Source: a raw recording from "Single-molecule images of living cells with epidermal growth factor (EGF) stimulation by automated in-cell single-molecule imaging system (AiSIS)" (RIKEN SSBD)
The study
In the group's paper on this system, serum-starved CHO-K1 (Chinese hamster ovary) cells expressing human EGFR-GFP were found, focused and imaged automatically, and a robot added EGF or mock solution.

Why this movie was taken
It is one of a plate series, one short movie per well from the inner 60 wells of a 96-well plate (33 available), collected to image the receptor across many wells automatically. There is no plate map: this well's EGF dose or mock treatment and the time since addition are unknown, and no addition is recorded during the movie. Grey is EGFR-GFP in the basal membrane, by TIRF at 488 nm (label and optics inferred from the paper). A spot may be one receptor, a cluster or unresolved neighbours. Single field, 37 µm across, 0.072 µm per pixel; 100 consecutive frames, 33 ms apart, 0 to 3.3 s. Already scaled to 8 bits (brightest spots may be clipped; brightness not comparable between movies), lightly smoothed, fixed contrast, no time binning or bleaching correction.

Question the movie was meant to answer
How are EGFR-GFP spots distributed on the basal membrane, and how, if at all, do their positions, number and brightness change over 3.3 s?

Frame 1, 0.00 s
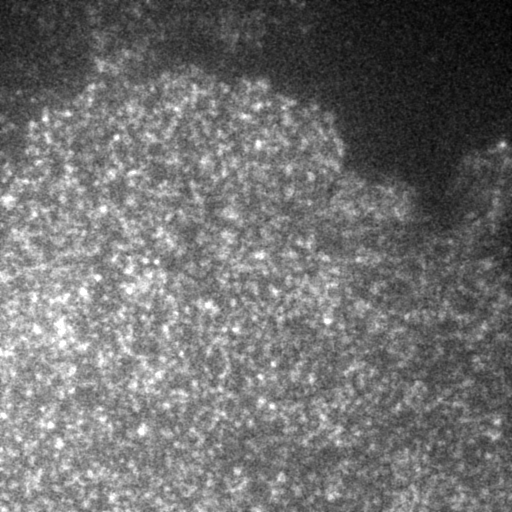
EGFR-GFP, a single-pass receptor tyrosine kinase, fills the adherent membrane of a CHO-K1 cell so densely that most receptors blur into a continuous mottle with brighter puncta standing out. CHO cells have little or no EGFR of their own, so the tagged human receptor probably supplies nearly all EGF sensing here. In other work, unliganded receptors diffuse laterally as monomers and some preformed dimers. EGF stabilises active dimers, which phosphorylate each other's tails, recruit adaptors such as Grb2, slow down, cluster and enter clathrin-coated pits. Over 3.3 s, the movie can test spot mobility and persistence, but not the whole response.

At the start, receptors cover the basal surface right up to a rounded, lobed margin, beyond which the bare glass is nearly dark. Signal is stronger in the cell body than in the low lobe beside the notch, where the membrane may sit farther from the glass or hold fewer receptors; uneven illumination could also contribute. Fainter membrane beyond the upper margin may belong to a neighbour or a loosely attached part of this cell. The brightest puncta could be clusters, coated pits, near-membrane endosomes or overlapping receptors. Such puncta can occur with or without EGF, so this frame cannot reveal the treatment.

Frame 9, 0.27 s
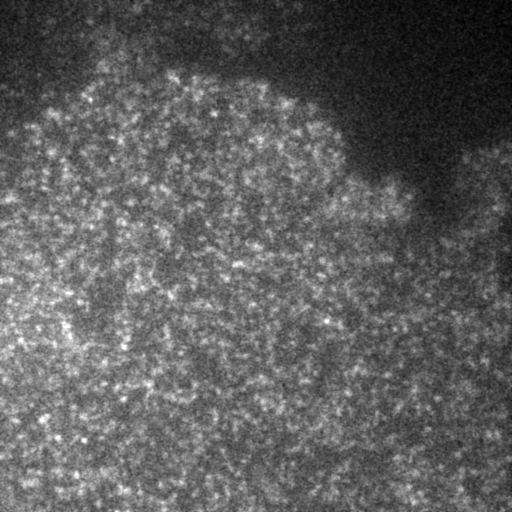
EGFR-GFP receptors are rearranging across the membrane while the cell itself holds still: the lobed margin and notch barely move, yet most of the fine mottle is redrawn within 0.27 s. Lateral diffusion probably accounts for much of this. At about 0.1-0.3 µm²/s, typical of mobile EGFR in other work, a receptor would travel roughly 0.3-0.6 µm, more than a spot's width. Shot noise and chance overlap add to the turnover, so vanished puncta need not mean dissociation or internalisation.

A few puncta stay put, including a bright one in the central cell body, as expected for confined clusters or coated pits. The whole body also dims steadily, most clearly where it began brightest, and the low lobe now contrasts less with it. GFP bleaching under uneven illumination fits better than endocytosis, which takes tens of seconds or longer. A patch a few micrometres wide in the left body darkens beyond its surroundings, perhaps through local membrane lift or receptor redistribution.

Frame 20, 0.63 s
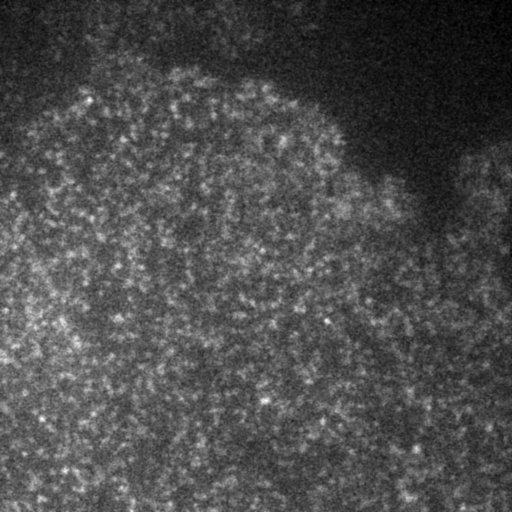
EGFR-GFP continues to mix within a stationary membrane, while a small subset stays held at fixed sites. Most of the mottle is redrawn again, but the bright punctum in the central body and another near the upper-left margin remain within about a spot's width for 0.36 s. A freely diffusing receptor would probably have wandered farther, so these sites look confined, perhaps by clathrin pits, clusters or the cortical skeleton. In the lower central body, another punctum stands out by about 0.47 s and is still there at 0.63 s. Receptors may have been captured there, or a receptor-bearing vesicle may have approached the membrane; formation of a whole coated pit normally takes longer.

The basal signal keeps falling, and a bright pair in the left body dims in place, consistent with GFP bleaching. The dark patch beside it dims in step with its surroundings, staying about a quarter below them. Membrane lift or local receptor depletion remains possible, since diffusion would need a second or more to refill it.

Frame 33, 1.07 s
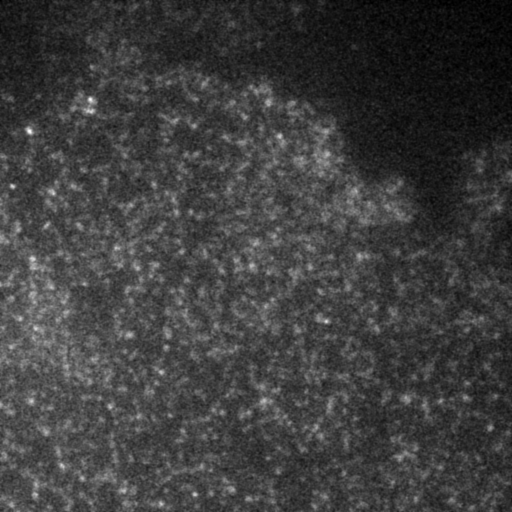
EGFR-GFP keeps exchanging through most of the basal membrane while a few sites hold their receptors. The central punctum has stayed within about a spot's width throughout this 0.43 s, and its own brightness hardly falls while the membrane around it loses about a fifth of its signal. A cluster bleaching at the membrane's rate should have dimmed too, so it may hold only one or a very few long-surviving GFPs. The lower central site flickers but still shows signal at the same place, so its receptors need not have left. Near the left margin, a punctum becomes distinct at about 0.87 s and brightens in place by 1.07 s. Receptors were probably trapped there, or a vesicle approached the glass, and chance overlap is less likely over 0.2 s. A second punctum now accompanies the upper-left one.

Whole-membrane dimming continues. The initially bright left body loses about 22% and the dim low lobe about 21%, so bleaching is nearly uniform here rather than fastest where the signal began strongest. The notch protrusion loses only about 6%. The dark patch in the left body stays about a quarter below its surroundings; lateral mixing has not filled it, so membrane lift or exclusion by a structure beneath remains plausible.

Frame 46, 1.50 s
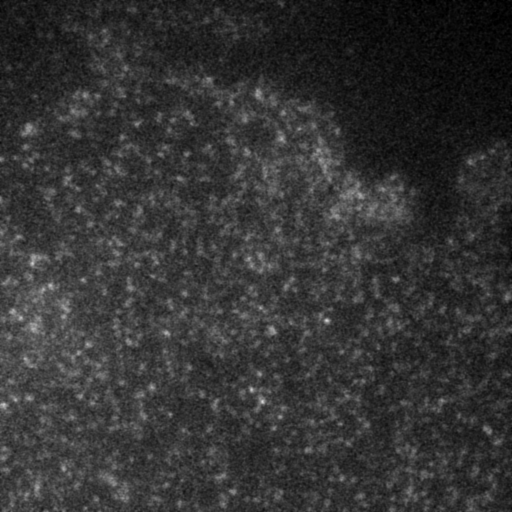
EGFR-GFP's apparently confined sites now diverge: the central punctum still holds within a spot's width at nearly steady brightness, 1.5 s into the movie, and the lower central site keeps its signal, now resolved into two neighbouring spots. By contrast, the upper-left pair drops to one spot by 1.13 s and fades into diffuse signal by about 1.37 s, while the left-margin punctum weakens and spreads in place. Bleaching and receptor release could both explain these losses. A left-body spot brightens briefly, then disappears between 1.20 and 1.27 s; one or a few receptors bleaching or leaving would suffice, and endocytosis is too slow.

The body continues to dim, but the protrusion at the notch still has about 73% of its starting signal, against 40-48% elsewhere, and now stands out. Weaker illumination alone is a poor explanation, because the low lobe began dimmer yet bleaches as fast as the body. Unbleached receptors may diffuse in from the upper membrane, plausibly over about 1 µm, or folded membrane may sit partly outside the excited layer. The left-body dark patch recovers from about 25% to about 10% below its surroundings between 1.2 and 1.4 s, so lateral mixing may be filling it.

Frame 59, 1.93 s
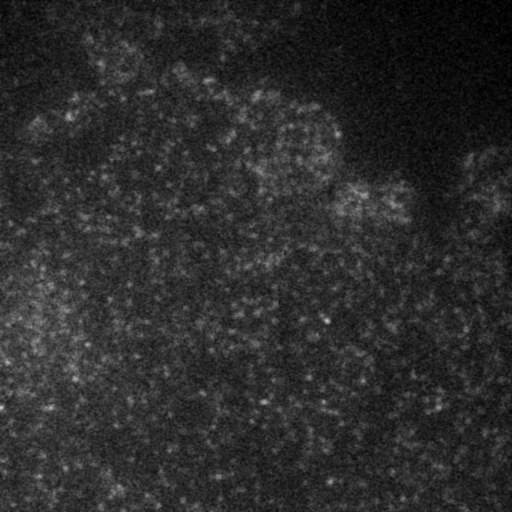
EGFR-GFP keeps mixing, and the distinction between receptors and the sites they occupy becomes clearer. The central punctum holds within a spot's width to 1.93 s, supporting stable confinement. Of the paired lower central spots, one remains recognisable, with flicker, while its neighbour is lost, so the two receptor groups were probably separate. A mid-body patch a few micrometres across stays enriched throughout, although its spots rearrange and its outline changes from round to elongated. Receptors may move through closely apposed or slightly folded membrane there, or be loosely corralled by cortex. A bright mid-body spot seen only at 1.57-1.60 s could be a briefly immobile receptor, GFP blinking or chance overlap.

The interior dims further, whereas the notch protrusion and a rim along the upper margin retain more signal. That edge-following pattern modestly favours resupply of unbleached receptors from the upper membrane over an illumination gradient alone, though diffusion could reach only about 1-1.5 µm inward by now.

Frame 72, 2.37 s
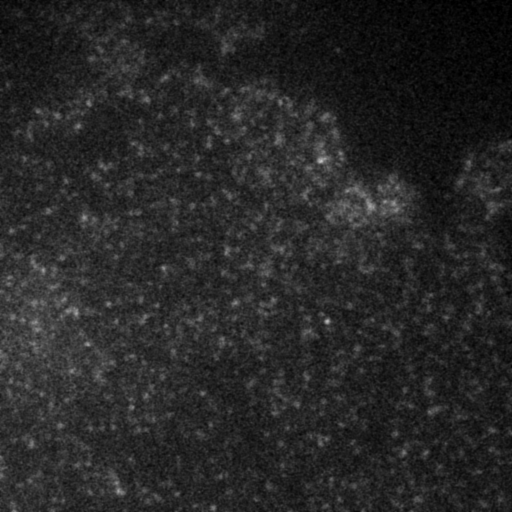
EGFR-GFP keeps redistributing within a cell outline that stays in place, and confinement shows several timescales. The central punctum holds within a spot's width to 2.37 s without dimming. The lower central spot, held there since about 0.5 s and clear again at 2.00 s, is lost within about two frames, by 2.07 s; its last GFP probably bleached or its receptor left, and internalisation would be slower. In the mid-body, another spot appears by about 2.1 s, is brightest at 2.27-2.30 s and has dimmed by 2.37 s. Receptors may have paused there for about 0.3 s in a cortical corral, though blinking or overlap could look alike. Near the right lobe's margin, a punctum brightens sharply at 2.33 s, where weaker signal had already flickered, and is still bright at 2.37 s. Receptors may revisit that spot, but so brief a signal cannot establish capture.

The interior continues to dim, probably by bleaching, while the right lobe and notch protrusion keep more signal. The lobe's enrichment spans several micrometres, so the resupply I favoured could explain only its outer rim; farther in, folded membrane lying partly outside the excited layer, and so bleaching more slowly, could contribute.

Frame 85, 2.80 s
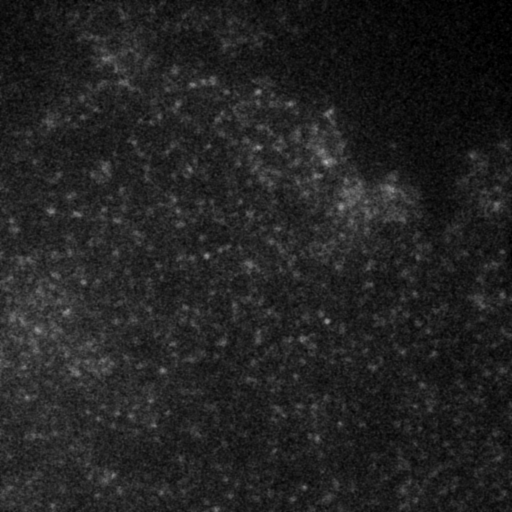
EGFR-GFP shows another hold amid continuing lateral exchange. In the mid-body, weak signal at 2.50 s becomes a distinct punctum by 2.67 s, peaks around 2.73 s and stays within a spot's width to 2.80 s. Receptors were probably slowed there by cortex or a small cluster. About 3-4 µm away, two spots stand out at 2.50 s; one is gone by 2.60 s, while signal at the other's site persists, fainter, to 2.80 s. Two other spots, held within about 0.1 µm for close to a second, one in the left body and one in the lower body, are lost at about 2.7-2.8 s within a few frames. Bleaching or release could explain these losses.

The central punctum has held its site for 2.8 s with nearly unchanged brightness, although most GFP in the membrane around it has bleached. That fits one or a very few immobile, long-surviving GFPs better than a large cluster; a receptor or fluorescent particle stuck to the glass would also stay fixed. Near the right lobe's margin, the 2.37 s punctum blurs into diffuse signal by 2.50 s, and a bright spot reappears about 0.4 µm away at 2.80 s. This weakens my suggestion of one revisited spot and favours chance crowding in receptor-rich membrane.

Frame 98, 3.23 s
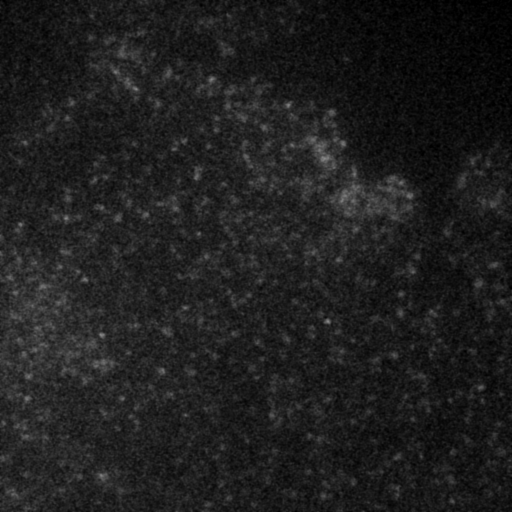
EGFR-GFP keeps exchanging through most of the membrane while some sites hold receptors for half a second or more. The central punctum keeps its brightness and position to 3.20 s, then drops by about a third in a single frame at 3.23 s. After 3.2 s of steady signal, that abrupt fall is more like one or a few GFPs going dark than a cluster bleaching gradually. In the mid-body, the sharp punctum dims by 2.93 s but signal recurs at its site from about 3.07 s, so blinking or recapture is more likely than simple release. A blurrier one about 3 µm away recurs in place until about 3.17 s, then merges into the mottle. In the left body, another spot stays within a spot's width for about 0.6 s.

On the rim of the right lobe, about 5 µm from the notch protrusion, a punctum brightens by 2.87 s, stays in place through 3.00 s, and fades by 3.17 s. At 3.00 s it heads a short row of spots along the edge, perhaps receptors in curved or ruffled edge membrane, although the outline itself does not advance.

The notch region remains enriched as its spots rearrange. Bleaching probably dominates the overall signal loss, so dimming and fewer distinct spots cannot be read as internalisation, nor do they reveal whether EGF was present.

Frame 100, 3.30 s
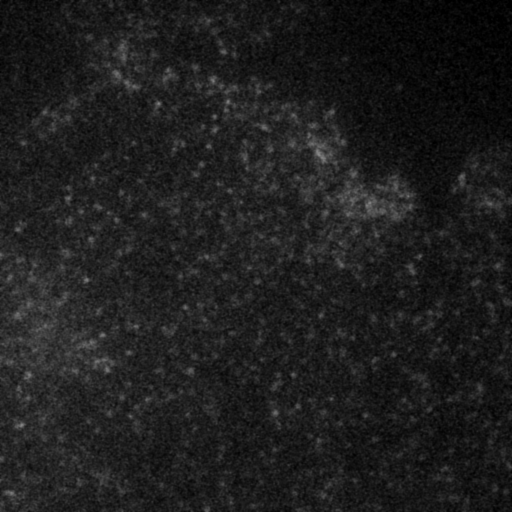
EGFR-GFP loses its longest-held site in the last 67 ms: the central punctum, fixed for 3.2 s, is almost gone at 3.27 s and absent at 3.30 s, with no comparable spot emerging beside it. An emitter that stays steady and then goes dark within about two frames is probably one or a few GFPs bleaching or blinking, on an immobilised receptor or one stuck to the glass. Sudden release cannot be excluded, but endocytosis would take far longer. The movie ends too soon to show whether the signal returns.

Elsewhere there is no new large-scale change. The lobed margin, the enriched notch protrusion and the receptor-rich right lobe beside it all stay in place, so the broad receptor pattern is stable even though individual spots are not. At 0.1-0.3 µm²/s, a receptor would typically move only about 0.15-0.3 µm in this time, roughly a spot's width or less, so shot noise contributes much of the change still seen in the fine mottle. Near the upper-left margin, a row of receptor spots about 2 µm long persists through all three frames, perhaps along a membrane fold or cell edge.

Overall, the movie supports mobile receptors alongside a minority of longer-lived sites. It shows no resolved internalisation and cannot reveal the EGF treatment.

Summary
EGFR-GFP diffuses in the adherent membrane of a CHO-K1 cell. In other work, EGF-bound dimers phosphorylate each other, recruit adaptors, slow and cluster, then enter coated pits. At 0.00 s, receptors form a dense mottle out to a lobed margin. Successive frames redraw the mottle, probably through diffusion plus shot noise, blinking and overlap, while the outline holds. The pattern blurs outward at first as diffusion near 0.1 µm²/s would do, then levels off, as expected if some receptors are confined.

A central punctum keeps its site and its brightness from 0.00 s to 3.20 s, then goes dark within about two frames and is absent at 3.30 s. The lower central site, distinct from about 0.47 s, is lost by 2.07 s. At least two dozen other spots stay near one place for about 0.5 s or longer, several for close to a second.

The body dims strongly by 0.63 s and falls to about 20-30% of its starting signal by 3.30 s, probably by GFP bleaching, so sparser spots stand out by 2.80 s. The notch protrusion keeps about half and stands out from about 1.5 s. No internalisation is resolved.

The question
The movie answers this partly. EGFR-GFP spots cover the whole basal membrane, densest and brightest in the left body at 0.00 s; by 3.30 s, the notch protrusion and parts of the right lobe are about as bright as the left body. Most spots cannot be followed for long, but comparing 0.00, 0.63, 1.93 and 2.80 s shows the central punctum fixed amid a changing mottle. Overall brightness falls throughout, and fewer labelled receptors are distinguishable late. Early crowding prevents a reliable count, and bleaching prevents reading the decline as receptor loss. Mobility is only roughly estimated, close to the 0.11 µm²/s reported for resting EGFR-eGFP in CHO cells, which falls to 0.07 after EGF (PMC6650801); that difference is too small to assign this well. Cluster sizes and the effect of EGF need a plate map or a before-and-after comparison.

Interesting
1. The notch protrusion and upper rim keep more signal than the interior. Unbleached receptors may enter from the upper membrane, but diffusion reaches only 1-2 µm, so folded membrane may contribute farther in. Weaker illumination alone fits poorly, because the dim low lobe bleaches like the body. Confidence in the pattern is high, in resupply low. Test by mapping illumination, using a membrane dye and bleaching the edge.

2. The central punctum holds its site to within tens of nanometres for 3.2 s, at steady brightness, then vanishes abruptly. That fits one or a few immobile GFPs, on a trapped or glass-stuck receptor, better than a large cluster bleaching gradually; it is also brighter than most held spots. Confidence in persistence and abrupt loss is high, in identity low. Test with labelled clathrin, step calibration and cell-free controls.

3. The left body keeps a diffuse glow at 3.30 s with few sharp spots, retaining about 29% of its signal against about 20% in the lower body. Receptors in endosomes or the secretory pathway just above the membrane could contribute, as could dense surface receptors or uneven illumination. Confidence is low. Test by varying TIRF depth, quenching surface GFP at low pH and labelling organelles.

